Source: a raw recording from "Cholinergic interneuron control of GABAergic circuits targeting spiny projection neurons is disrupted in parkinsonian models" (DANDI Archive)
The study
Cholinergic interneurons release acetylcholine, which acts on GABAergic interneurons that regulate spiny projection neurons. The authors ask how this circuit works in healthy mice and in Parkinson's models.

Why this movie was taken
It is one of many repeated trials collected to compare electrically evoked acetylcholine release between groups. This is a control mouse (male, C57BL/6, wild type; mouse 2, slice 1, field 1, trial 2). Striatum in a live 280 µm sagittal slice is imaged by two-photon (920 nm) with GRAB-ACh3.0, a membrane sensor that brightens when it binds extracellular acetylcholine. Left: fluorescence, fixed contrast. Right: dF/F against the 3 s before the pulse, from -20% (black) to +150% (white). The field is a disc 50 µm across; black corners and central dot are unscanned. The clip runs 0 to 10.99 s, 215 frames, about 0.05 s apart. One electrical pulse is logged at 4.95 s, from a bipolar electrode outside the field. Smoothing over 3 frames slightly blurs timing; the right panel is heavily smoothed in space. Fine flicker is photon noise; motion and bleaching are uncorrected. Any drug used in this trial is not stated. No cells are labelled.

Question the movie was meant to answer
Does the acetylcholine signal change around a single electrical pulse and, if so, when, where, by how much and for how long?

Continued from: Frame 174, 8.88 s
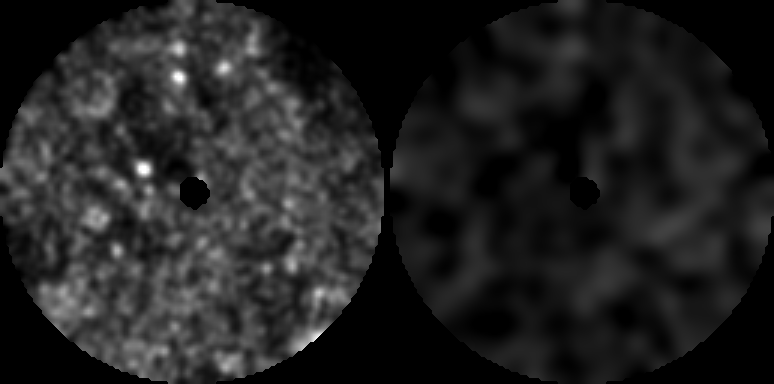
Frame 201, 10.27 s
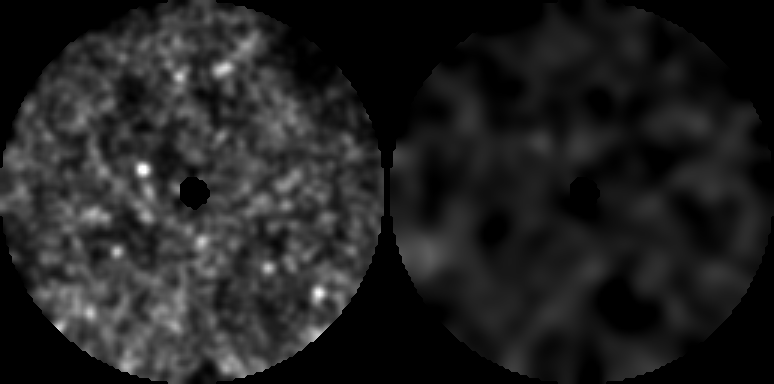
The striatal neuropil stays at its acetylcholine baseline from 3.9 to 5.3 s after the pulse, and the cholinergic axons show no late shared release. The dip above and left of the unscanned centre is gone by 9.14 s, when a faint rise lies near its place and a new dip sits to the right. Such a quick reversal supports noise over a local fall in acetylcholine.

The patch near the lower left margin at 10.27 s is the brightest here, but it was not clear at 10.07 s and appears alongside an equally marked dip at lower right. One varicosity could have released there, but only a slow fade in place would support that.

The interneurons are probably firing independently again. A pulse recruits many axons at once, whereas scattered spikes each add a little acetylcholine that is soon broken down, which could explain why only the evoked release stands out.

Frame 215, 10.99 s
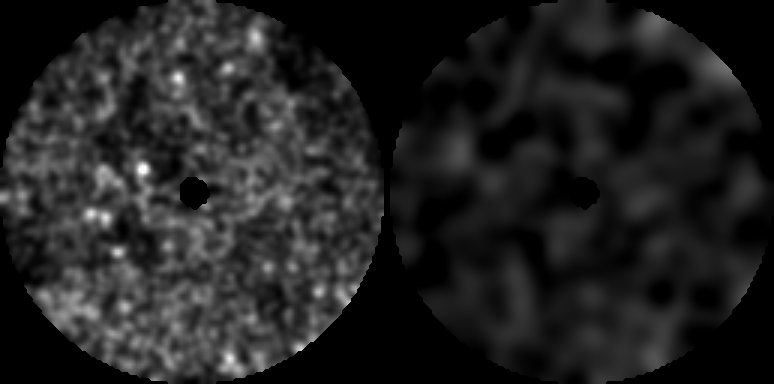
The striatal neuropil ends the recording near its acetylcholine baseline, about 6 s after the pulse, without a second shared release from the cholinergic axons. The patch near the lower left margin at 10.27 s is gone by 10.37 s, faster than the evoked signal faded in this field, so it was probably noise. Rises and dips both look stronger at 10.99 s, probably because the last frame has fewer neighbours to average. The rise at the upper right margin borders sensor-poor tissue, where a few photons count heavily. The whole field is about 4% below its reference level and about 12% below its start, a steady loss that bleaching or settling explains.

Over the whole trial, the only clear event is one broad, uneven rise at the pulse. It averages about 45% dF/F at its maximum, halves in about 0.13 s, and is below a tenth of that maximum within about half a second. Many varicosities released together and acetylcholinesterase then cleared the transmitter is the likeliest account. The sensor's own kinetics and the unstated drug condition limit how exactly one trial can measure release or clearance.

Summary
Cholinergic interneurons spread dense axons through the striatal neuropil. Their acetylcholine acts on muscarinic and nicotinic receptors until acetylcholinesterase breaks it down. From 0 to about 4.9 s, the neuropil shows no clear coordinated release: dF/F patches come and go as smoothed photon noise would. One exception, a rise of about 20% up and left of the centre from about 0.7 to 1.6 s, lasts too long for noise, but a dip beside it suggests a slight focal change. The whole field also sinks slowly, from about 7% above the reference at the start to 4% below it at the end, as bleaching or settling would make it. Scattered spontaneous release may be hidden there, and steady release would be folded into zero.

Around the logged pulse at 4.95 s, the axons appear to release together. The sensor brightens across most of the field between 4.93 and 4.98 s, and the field average peaks at about 45% at 5.03 s, with more than 100% beside the centre. The signal then falls everywhere together, to about 25% at 5.14 s and 14% at 5.24 s, close to an exponential with a time constant near 0.19 s. Only 3–4% is left above the drifting baseline by 5.55 s, with a doubtful tail of about 2% to 6.3 s. Breakdown by acetylcholinesterase probably explains most of this fall. No second shared release follows before 10.99 s.

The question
Yes, the acetylcholine signal changes, and the movie answers the question fairly well for this trial. When: a shared rise starts at the pulse, to within a frame; the slight lift at 4.88 s comes from smoothing. Where: most of the disc, unevenly, with gaps near zero. The centre leads the margin by about a frame, but so it does in other fields, so this is scan order and no outward spread is shown. How much: about 45% on average at 5.03 s, with half of the neuropil between roughly 30 and 60%. The maximum spans more than one scan, so it is not a one-frame artefact. How long: half gone in about 0.13 s, nine-tenths gone in about 0.45 s. Frames from 4.88 to 5.55 s show this best. The decay mixes clearance with the sensor's own dimming, and the drug condition is unknown. Size varies widely between control fields: the three others examined peak at roughly 15–95%.

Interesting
1. The evoked rise is patchy, with silent gaps up and left of the centre, near the top and at lower right. Much of this tissue was nearly as bright as average before the pulse, so scarce fluorescence alone does not explain the silence. I favour fluorescence that cannot respond, such as autofluorescence or sensor inside cell bodies, partly because most bright spots also stay unchanged; unevenly spaced release sites remain possible. Averaging trials in this field, then saturating the sensor with acetylcholine and labelling cholinergic axons, would separate these.

2. The signal halves in about 0.13 s here and in 0.15–0.27 s in five other fields, control and Parkinson's-model, so a fast decline is reproducible. In other striatal slices, blocking acetylcholinesterase prolongs the signal of this sensor after one pulse (PMC13449880), so breakdown probably shapes it here too. Whether the sensor or the enzyme sets this field's rate is open; an acetylcholinesterase inhibitor in the same field would test it.

3. No field-wide fall below baseline follows the release once the slow drift is allowed for; the low signal at 6.68 s lies on that drift. Interneurons may not pause, or tonic acetylcholine may be too low for a sensor that half-saturates near 2 µM (PMC13174615). I am unsure. Recording interneuron spikes during imaging, and measuring tonic signal with a muscarinic antagonist that blocks the sensor, would help.

